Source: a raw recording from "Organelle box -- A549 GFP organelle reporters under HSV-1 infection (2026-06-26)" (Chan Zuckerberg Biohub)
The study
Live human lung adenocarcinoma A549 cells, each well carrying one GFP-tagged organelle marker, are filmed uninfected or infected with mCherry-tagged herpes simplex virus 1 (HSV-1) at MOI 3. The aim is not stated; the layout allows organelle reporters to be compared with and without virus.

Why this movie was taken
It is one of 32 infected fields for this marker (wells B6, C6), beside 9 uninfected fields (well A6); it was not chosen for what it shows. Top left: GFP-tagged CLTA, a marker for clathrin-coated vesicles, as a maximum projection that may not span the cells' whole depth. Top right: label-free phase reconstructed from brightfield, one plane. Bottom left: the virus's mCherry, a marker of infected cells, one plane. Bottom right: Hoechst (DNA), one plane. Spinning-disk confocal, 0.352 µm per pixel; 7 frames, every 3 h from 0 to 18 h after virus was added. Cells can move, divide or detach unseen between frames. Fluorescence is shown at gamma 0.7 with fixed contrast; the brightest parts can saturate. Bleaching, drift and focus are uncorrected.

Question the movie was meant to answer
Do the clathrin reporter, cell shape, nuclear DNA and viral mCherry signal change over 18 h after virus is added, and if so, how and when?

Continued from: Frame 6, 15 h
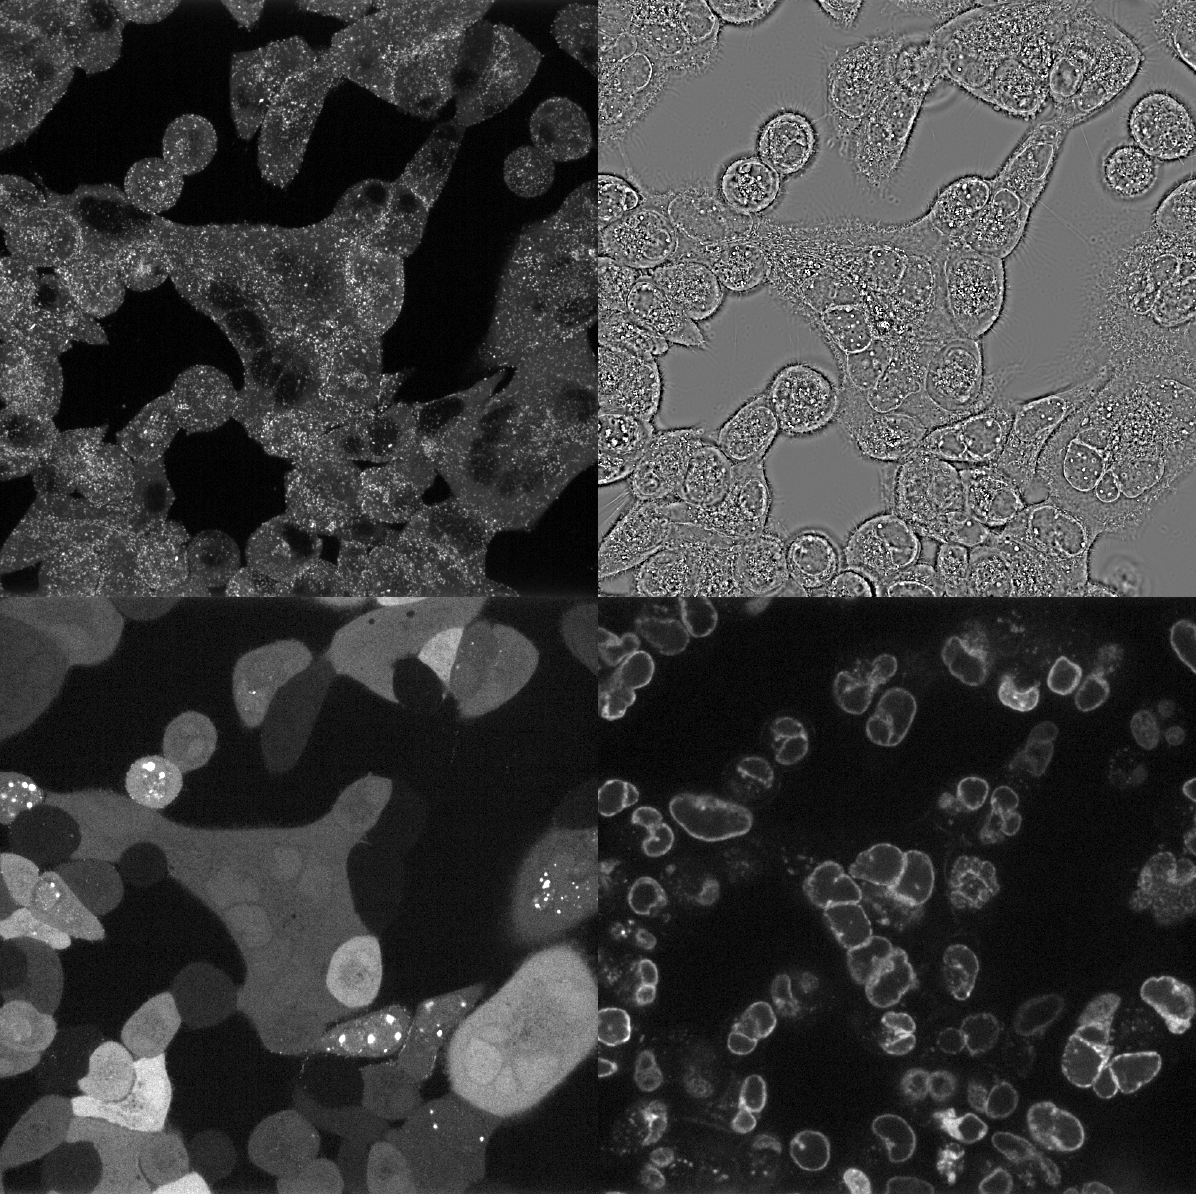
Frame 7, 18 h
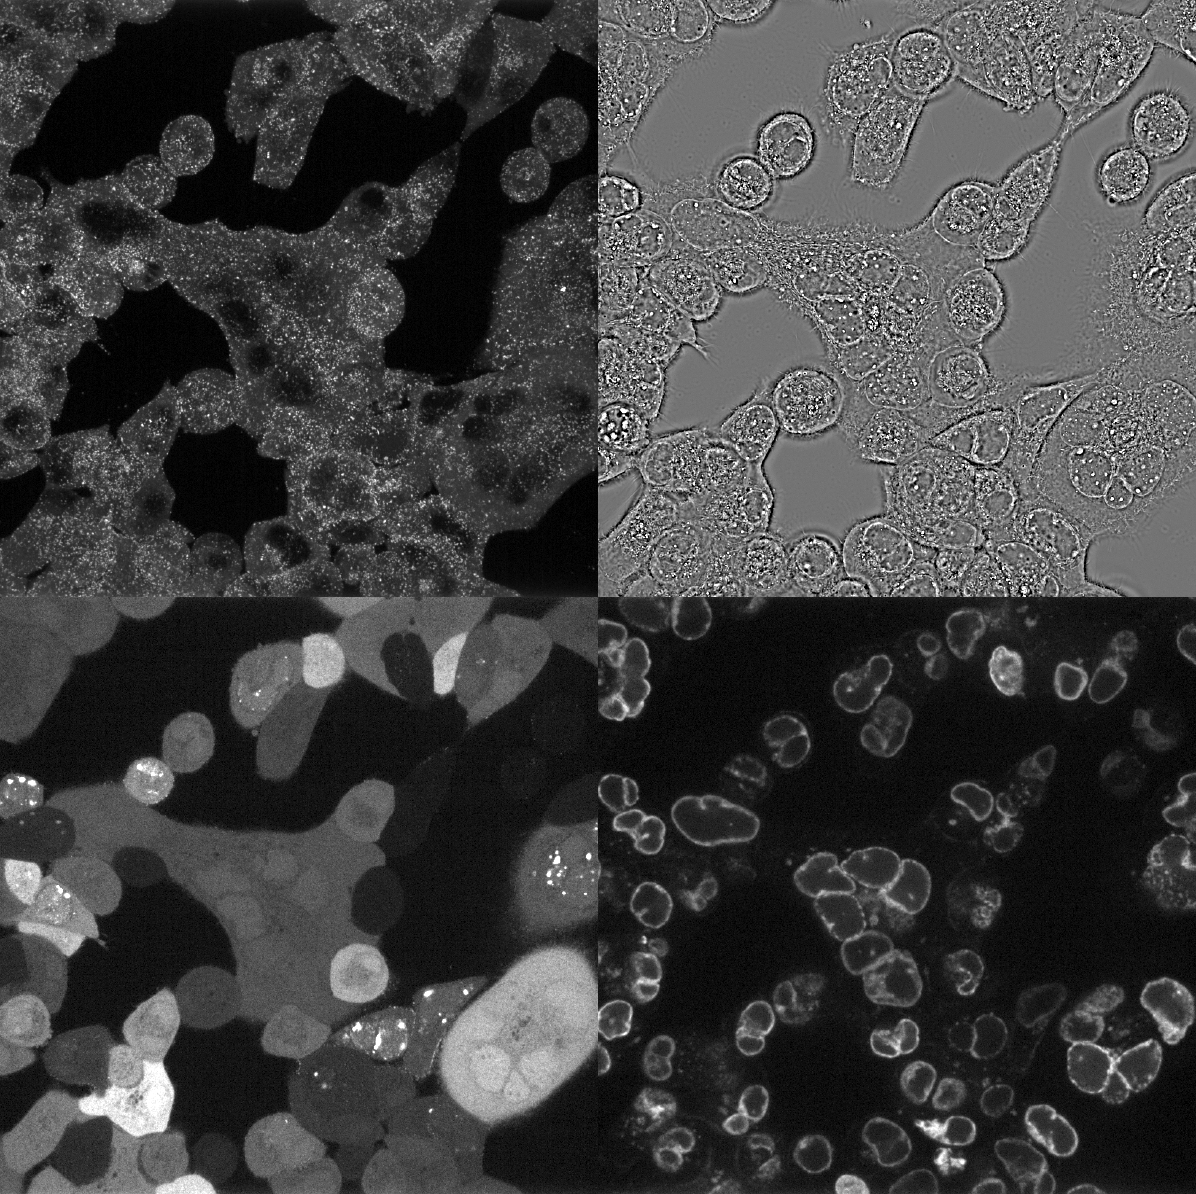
HSV-1 expression is still rising cell by cell while the sheet's shape has nearly settled. Several dim cells brighten modestly, and a large dim cell beside the spotted pair gains its first bright spots. A compact cell at the upper edge appears abruptly with bright mCherry. It was out of focus in phase before, and its nuclei appear in the Hoechst plane only now, so it has probably moved into the imaged plane and does not show a sudden surge of expression.

Two detached round cells remain almost dark, and their small, weakly stained nuclei lack the thin-rimmed form, so infection may be late, weak or absent there.

The round cell at the lower end of the central multinucleate cell has gone from dimmer to clearly brighter than the adjoining cytoplasm, with a sharp border; the one at its upper edge is also bounded. Each is therefore probably a separate cell expressing at its own pace. The central cell still shares mCherry around its packed nuclei, which fits either fusion or an old multinucleate cell.

In the brightest multinucleate cell, nuclei remain only slightly above cytoplasm, with no sign of growing nuclear accumulation. Thin-rimmed nuclei persist. CLTA puncta stay widespread and scattered, so clathrin coats outlast the rounding and chromatin displacement.

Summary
HSV-1 turns the nucleus into a site for making viral DNA and uses host membranes to finish its particles, so infection can reach chromatin, adhesion and clathrin traffic together. At 0 h the A549 sheet was nearly confluent, with CLTA in fine puncta and in juxtanuclear clusters, probably trans-Golgi/endosomal coats. Small gaps grew slightly by 3 h, before any mCherry. By 6 h some nuclei had DNA-poor interiors and thin rims, probably because replication compartments were displacing chromatin, as shown in other cells (PMC6832731), and mCherry was just detectable. By 9 h the sheet had retracted widely and many cells expressed mCherry. Between 9 and 12 h one multinucleate cell probably fused with a neighbour. From 12 to 18 h hollow nuclei were the common form, expression rose unevenly, bright mCherry spots appeared in more cells, and net retraction stopped. CLTA puncta persisted while dense clusters became sparser, so coat assembly probably outlasts the compact organisation of the sorting compartments. A few cells remained almost dark at 18 h.

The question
Largely answered. All four change. Cell-free area goes from about 1% (0–3 h) to 7% at 6 h, 24% at 9 h and about 30% from 12 h. Hollow nuclei rise from almost none to about 15% at 6 h, 43% at 9 h and 70% from 12 h. mCherry is absent at 0 and 3 h, faint at 6 h, widespread but uneven at 9 h, and still rising at 18 h. CLTA goes from clustered plus punctate to mostly scattered puncta by 15–18 h. In two uninfected fields mCherry stayed at background, hollow nuclei were at most 5%, CLTA clusters remained and gaps closed, so infection is the likely cause of the hollowing and retraction, although those fields began sparser and come from one well. Two other infected fields repeat the nuclear, mCherry and shape changes, but one shows hollow nuclei at 6 h with almost no gaps, so whether shape or nuclei change first is not settled. CLTA cluster loss is weaker in them, rounding alters the projection, and vesicle traffic itself was not measured.

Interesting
1. Nuclear hollowing and mCherry go together but not exactly. At 6 h most hollow nuclei had no detectable mCherry; at 9 h about a quarter did not, against three quarters of the other nuclei; at 18 h none of those scored was fully dark. Replication may run ahead of the reporter. Onset of HSV-1 reporters can differ by more than 3 h between cells (PMC5671993). I am confident of the mismatch, less of its cause; staining for ICP4 and ICP8 would test it.

2. Bright mCherry spots form in a subset of cells, often ones with only moderate diffuse signal. They could be viral assemblies or aggregates, or a second form of the reporter; confidence is low because the fusion is unknown. Sequencing the reporter, then co-staining for capsid and replication proteins, would help.

3. A dark cell separated by a gap from a multinucleate mCherry-positive cell at 9 h lies in one continuous, evenly filled cell with it at 12 h. Fusion is the best reading, with moderate to high confidence; overlap is the main alternative. In the central multinucleate cell, nuclei also gather into one packed arc, but there fusion and contraction are harder to tell apart. Mixing differently labelled cells, imaging every few minutes and using a fusion-defective glycoprotein B mutant would separate these.

